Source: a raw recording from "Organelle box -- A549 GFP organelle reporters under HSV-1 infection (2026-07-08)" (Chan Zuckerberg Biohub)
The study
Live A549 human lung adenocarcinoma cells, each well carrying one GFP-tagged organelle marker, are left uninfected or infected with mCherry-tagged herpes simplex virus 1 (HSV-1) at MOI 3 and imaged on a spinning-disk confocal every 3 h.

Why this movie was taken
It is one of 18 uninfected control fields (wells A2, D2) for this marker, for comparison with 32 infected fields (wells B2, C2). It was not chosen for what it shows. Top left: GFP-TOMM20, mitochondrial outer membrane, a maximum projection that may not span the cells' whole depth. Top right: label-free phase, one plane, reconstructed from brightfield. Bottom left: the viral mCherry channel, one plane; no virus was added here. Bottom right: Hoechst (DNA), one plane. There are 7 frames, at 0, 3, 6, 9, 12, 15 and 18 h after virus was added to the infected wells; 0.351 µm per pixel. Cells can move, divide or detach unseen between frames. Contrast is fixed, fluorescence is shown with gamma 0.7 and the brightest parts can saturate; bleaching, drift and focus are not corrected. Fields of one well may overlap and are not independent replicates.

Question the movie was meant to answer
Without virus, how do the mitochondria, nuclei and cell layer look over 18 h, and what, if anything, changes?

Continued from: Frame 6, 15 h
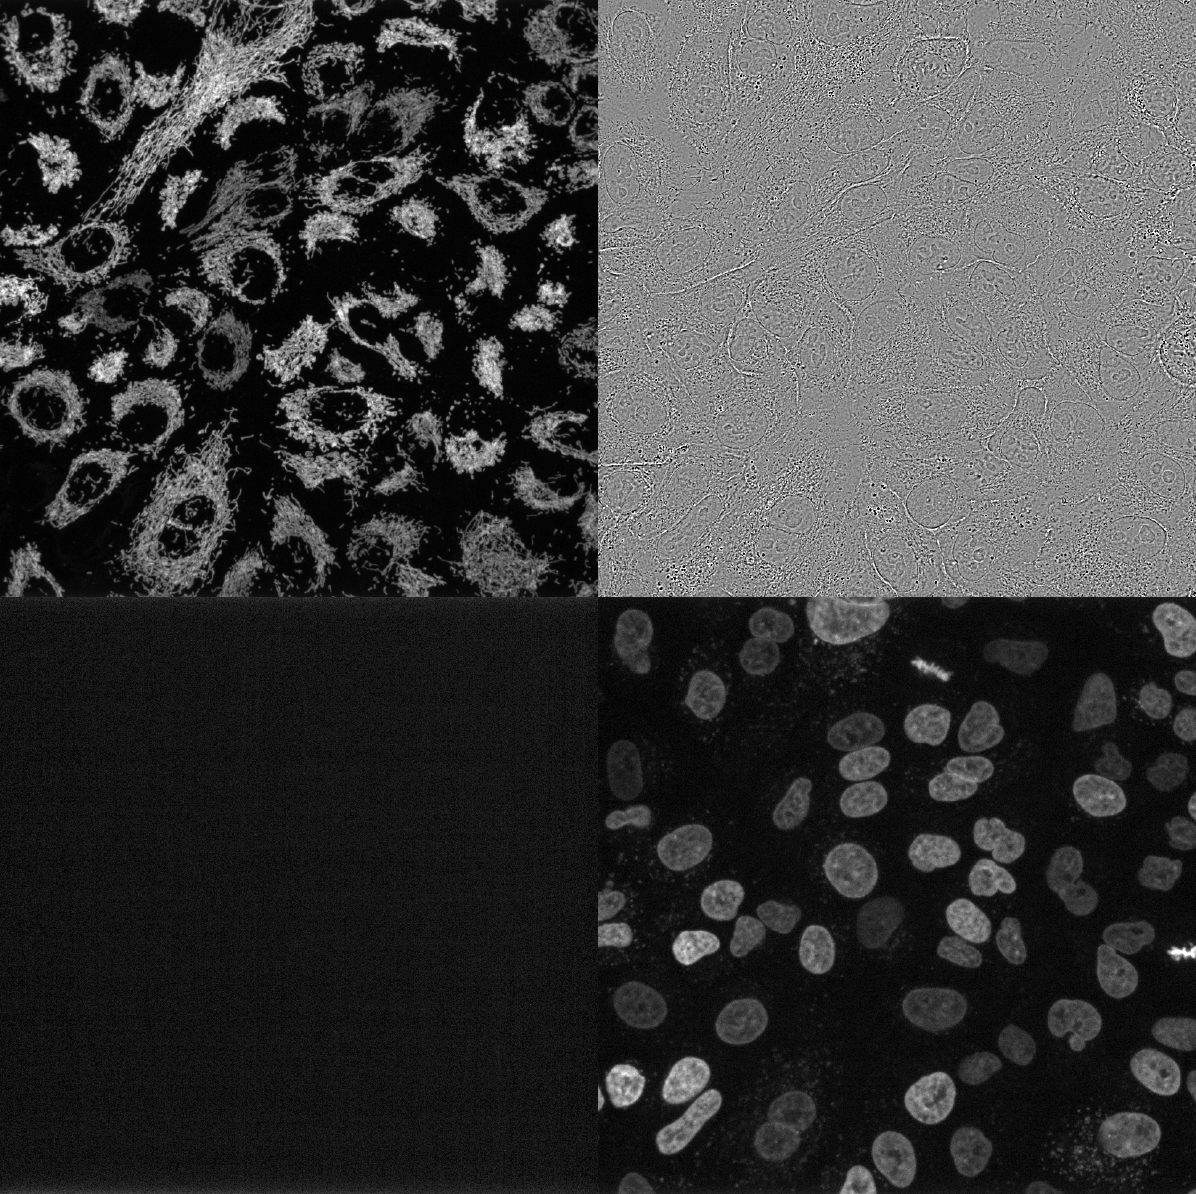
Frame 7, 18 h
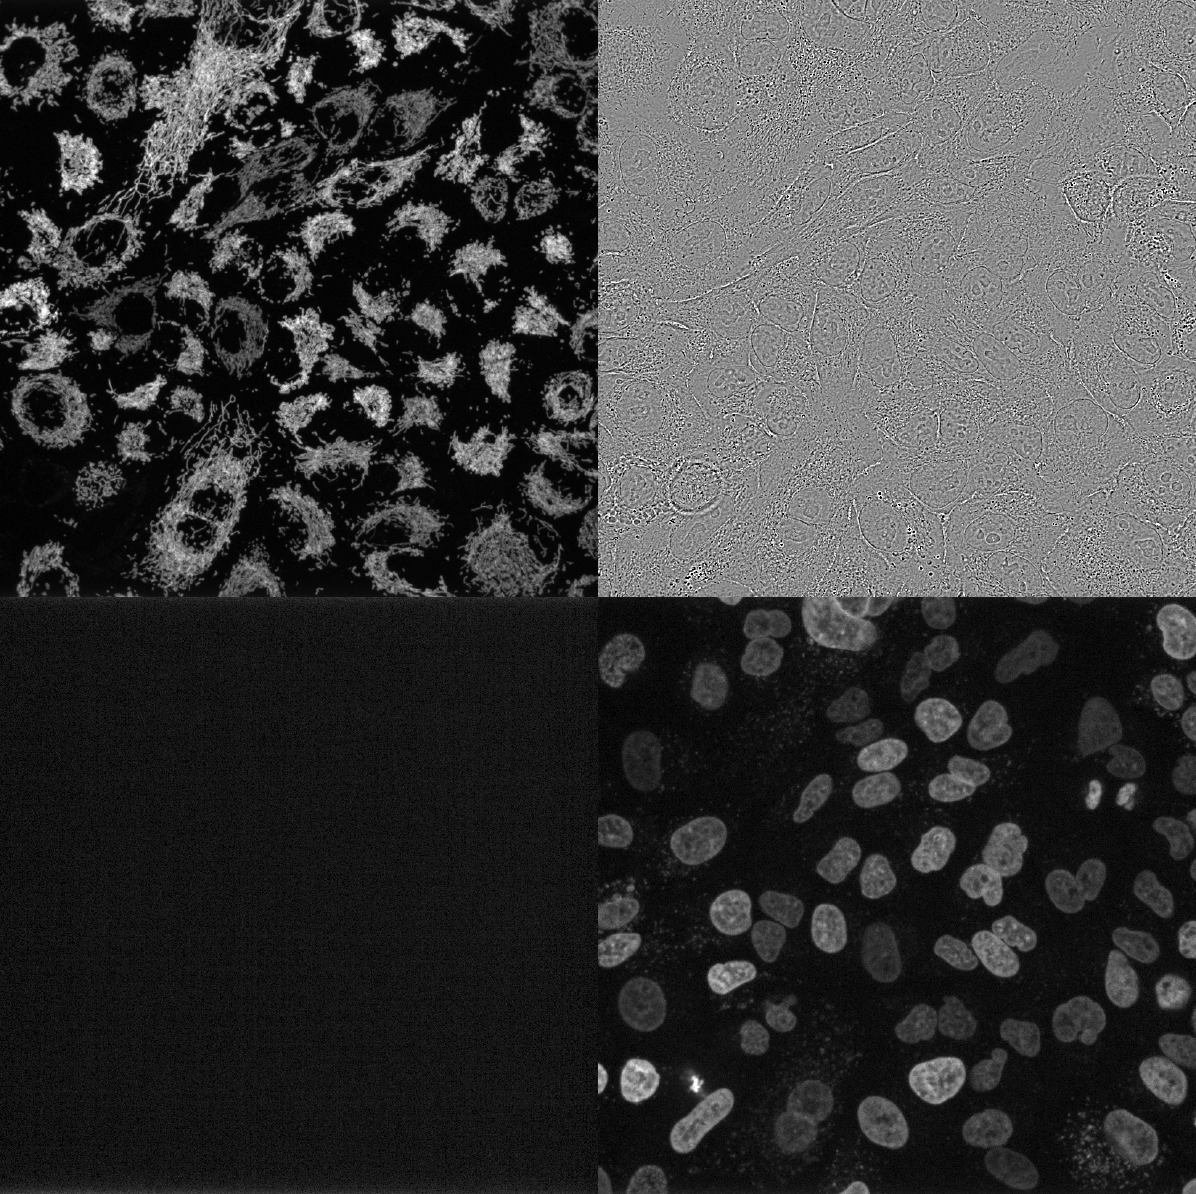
The sheet is still dividing at 18 h, with no sign that crowding has stopped it. Both metaphase cells have probably finished. Two nuclei flank the upper one's former plate position, mitochondria mainly on their outer sides. Where the other plate stood, at the edge of view, lie a small, bright, compact nucleus ringed by mitochondria and a probable sister cut off by the edge. Three cells with mitochondrial rings at 15 h have probably also divided, two in the centre and one toward the lower side, each replaced by paired nuclei with separate clusters. Another cell with a mitochondrial cap over one large, dim nucleus at 15 h has likewise given way to two smaller dim nuclei, so rings are not a required prelude to division.

Near the right side, another ringed cell has reached late anaphase or telophase, with two compact chromatin masses in rounded daughters. Its mitochondria surround both masses, so inheritance from opposite poles is common rather than universal. A cell at lower left has rounded up around condensed chromatin, its elongated network now short, scattered pieces; this is probably mitosis, though one Hoechst plane cannot exclude early death.

The large lower cell keeps two nuclei in one network, strengthening the binucleate reading. Without virus, then, compact clusters multiply as daughters accumulate, while interphase mitochondria remain mostly filamentous and fragmentation accompanies individual mitoses.

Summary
A549 cells grow as a crawling, dividing sheet, moving mitochondria around the nucleus and sharing them between daughters at division. At 0 h about an eighth of the field was open and many cells held mitochondria in a cap beside the nucleus. Open substrate fell to about 8% at 3 h, 4–5% at 6 h and 2% at 9 h, and by 12 h cells had closed the last pocket. Around isolated nuclei, mitochondrial encirclement rose from about 47% to 75% by 9 h, then fell back to about 60% at 18 h, perhaps as capped daughters accumulated. Another field of the same well showed no such clear rise.

Mitosis continued throughout: a prometaphase-like ring at 0 h, a ragged plate at 6 h, probable prophase at 9 h, plates at 15 h and separating chromatin at 18 h. By rough count, nuclear profiles rose from just under 60 to about 80, by division and some entry from outside, including a giant-nucleus cell at the upper edge by 9 h. Mitochondria in rounded mitotic cells became short pieces outside the chromosomes, then reappeared as compact clusters in probable daughters. Fission and spindle exclusion probably explain this, but neither was measured. Interphase networks stayed mostly filamentous.

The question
The movie answers the descriptive question clearly for this field. Without virus, the sheet fills its gaps (0, 6, 9 and 12 h), cells keep dividing, nuclei become more crowded, and small paired nuclei with compact mitochondrial clusters become commoner (15 and 18 h). Fragmentation accompanies individual mitoses (6, 15 and 18 h) and does not spread through the sheet. The viral channel stays at background. Two other uninfected fields, one from the other control well, also closed their gaps by 15–18 h and gained nuclei.

It answers mechanism only partly. Three-hour gaps make most mother–daughter links probable, and a single Hoechst plane cannot always separate mitosis from death. TOMM20 reports neither respiration nor membrane potential. Nuclear Hoechst and GFP brightness decline slowly, so dimming alone should not be read as biology. One field cannot identify a virus effect.

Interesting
1. Mitochondrial layout may follow the cell cycle. Several ringed cells at 15 h were replaced by 18 h with paired nuclei and compact clusters, mostly facing outward. One pair seen at 9 h apparently kept this polarity to 18 h. Rings might mark larger, later-cycle cells, but larger nuclei were only weakly more encircled, some rings persist undivided and one capped cell also divided. Confidence is moderate for polarity and low for cycle stage. Test with FUCCI, centrosome and TOMM20 imaging every 5 minutes.

2. The large lower cell kept two touching nuclei in one network from 0 to 18 h without visible division, suggesting a binucleate, perhaps arrested cell. Confidence is fairly high for binucleation and low for arrest. Test with a membrane label, DNA content, p21 staining and longer tracking.

3. Hoechst-positive cytoplasmic specks surround the nuclei of some large cells from 0 h, and detected specks become about three times denser by 18 h. They rise in two other uninfected fields too, and were not detected over bare substrate. GFP-TOMM20 is not clearly brighter at the specks than beside them, which gives no support for mitochondrial nucleoids, though the two image planes differ. Dye-loaded lysosomes or mycoplasma remain possible. The rise is clear; the identity is unknown. Test with TFAM and LAMP1 staining and mycoplasma PCR.

